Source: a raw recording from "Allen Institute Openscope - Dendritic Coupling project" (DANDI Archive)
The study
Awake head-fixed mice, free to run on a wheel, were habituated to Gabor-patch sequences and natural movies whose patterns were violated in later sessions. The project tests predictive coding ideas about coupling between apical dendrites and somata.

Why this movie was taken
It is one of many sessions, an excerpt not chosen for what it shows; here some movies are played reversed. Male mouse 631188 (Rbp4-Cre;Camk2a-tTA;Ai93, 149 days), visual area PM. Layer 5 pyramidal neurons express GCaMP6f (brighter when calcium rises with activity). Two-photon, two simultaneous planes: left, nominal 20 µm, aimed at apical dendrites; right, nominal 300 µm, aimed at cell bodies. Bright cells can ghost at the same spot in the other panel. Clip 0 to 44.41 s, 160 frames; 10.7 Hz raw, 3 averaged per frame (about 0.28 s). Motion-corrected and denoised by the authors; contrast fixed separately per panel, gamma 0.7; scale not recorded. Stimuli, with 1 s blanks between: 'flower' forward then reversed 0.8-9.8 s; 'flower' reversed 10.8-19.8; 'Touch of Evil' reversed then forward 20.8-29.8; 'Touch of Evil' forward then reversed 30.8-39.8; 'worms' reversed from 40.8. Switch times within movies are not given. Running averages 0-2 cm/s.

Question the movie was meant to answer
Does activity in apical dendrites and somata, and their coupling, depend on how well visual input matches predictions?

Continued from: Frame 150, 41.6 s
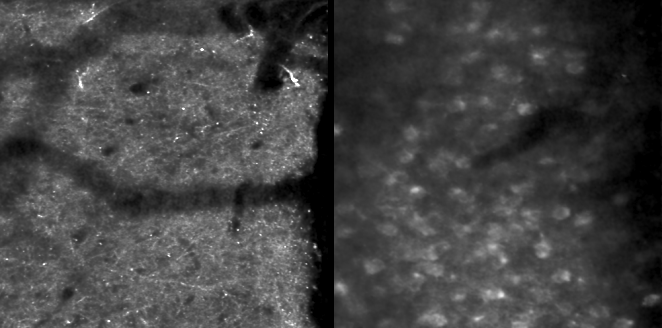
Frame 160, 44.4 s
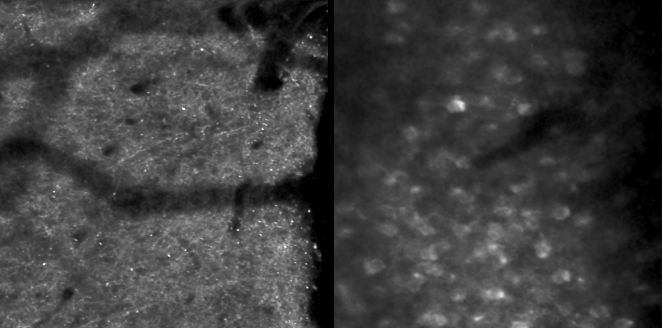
Layer 5 activity broadens briefly 1.1 to 1.4 s into reversed "worms", then narrows to a few somata as the clip ends. At 41.9 to 42.2 s about as many somata are active as at 3.4 s, many of them in the cluster, and one at the far edge of the field surges, yet only thin tuft segments strengthen between the penetrating vessels. The population has mostly settled by 43.0 s.

The thick tuft segments do not share one time course. Those farther from the large vessel are nearly dark by 42.2 s, whereas the one beside it dims slowly, with a trace left at 43.6 s. A row of puncta below it persists similarly, probably a winding branch or beaded axon. Slower clearance in a thicker branch or continued calcium entry could explain this, and still no soma matches.

A soma at the field's opposite edge peaks at 43.9 s and is nearly gone by 44.4 s. The cell beyond the vessel tip rises at 43.9 s, peaks at 44.1 s and is fading at the end, and its short tuft segment lights with it once more. The repeated match supports coupling in that neuron, while the broad somatic event with little tuft response shows how variable the two planes are together. Without repeats or forward "worms", no effect of reversal can be inferred.

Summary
Layer 5 pyramidal neurons in PM link deep somata to apical tufts near the pia. Spikes admit calcium at the soma and can propagate back into the tuft, while, in other work, strong tuft input can trigger dendritic calcium spikes that promote bursts. GCaMP6f reports the calcium in both compartments, but not its source.

Here the nearly still mouse's neurons fired sparsely and in turn, over a mostly steady population. Broad co-activations interrupted this at 3.4, 13.1 and 19.3 s during "flower" and at 42.2 s during "worms", with weaker ones at 29.6 to 29.9 and 39.4 s. Those at 3.4 and 19.3 s broke up within about a second, but the one at 13.1 s ran on into about two more seconds of intense firing. At 29.9 and 42.2 s many somata rose with little tuft. Tuft segments often flared with somata and usually faded first. Activity was lowest around 21.2 to 22.9 s and 27.4 to 29.0 s, in the first "Touch of Evil" block, then recovered. By 44.4 s the tuft was quiet, with the cell beyond the vessel tip still bright.

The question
The movie does not answer whether prediction match changes activity or coupling. It does show that soma and tuft are coupled in some cells, because the same pairs recur. A soma set apart from the cluster fired with the same branching segments at 11.2 and 33.8 s. The cell beyond the vessel tip lit one short segment in seven of its nine main flares, but not at 29.9 or 31.3 s. A cluster cell and its branch matched at 3.6, 13.7 and 34.9 s. A soma across the deep vessel matched one long branch at 28.2 and 33.0 s, with very different somatic amplitudes, so coupling strength varies. Other matches failed: branches lit with the vessel-tip soma at 5.3 s returned at 16.5 s without it. No branch was traced to its soma.

Co-activations occurred in forward-first and reversed "flower", but switch times are unknown and each block appears once. A forward-only session from this mouse, then running, also contains them, so reversal is not required. The quieter "Touch of Evil" differs in content as well as time. Order at onset is below the roughly 0.28 s resolution.

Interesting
First, tuft segments flared without somatic partners at 16.5, 24.6 and 37.4 s, and a thick segment by the large surface vessels lasted from 41.3 s to about 43.6 s. In V1 layer 5 neurons only 1.4% of tuft events lacked a somatic one, while about 40% of somatic events faded before the tuft (PMC6974354). Out-of-plane owners are therefore likelier than local dendritic spikes, and soma-only events may be spikes that failed to invade; confidence is moderate. Sparse labelling with fast imaging of whole cells would test this.

Second, calcium cleared sooner in tufts than in somata. Half a second after the 33.0 s event the branch kept about a fifth of its displayed peak and its unsaturated soma about two thirds. Slower somatic decay is known in these cells (PMC6974354). Thin branches may extrude calcium faster, or somata may keep spiking; somatic electrical recording would separate them.

Third, co-activations were followed by a few intense cells (3.4 to 3.9 s, 13.1 to 14.0 s). Recruited inhibition might restrict firing, though changing visual features could do the same; this is speculative. Epileptiform events of related lines are unlikely, as none was seen in 11 mice of this genotype with intact Cre dependence (PMC5604087). Repeats, pupil tracking and interneuron imaging would help.

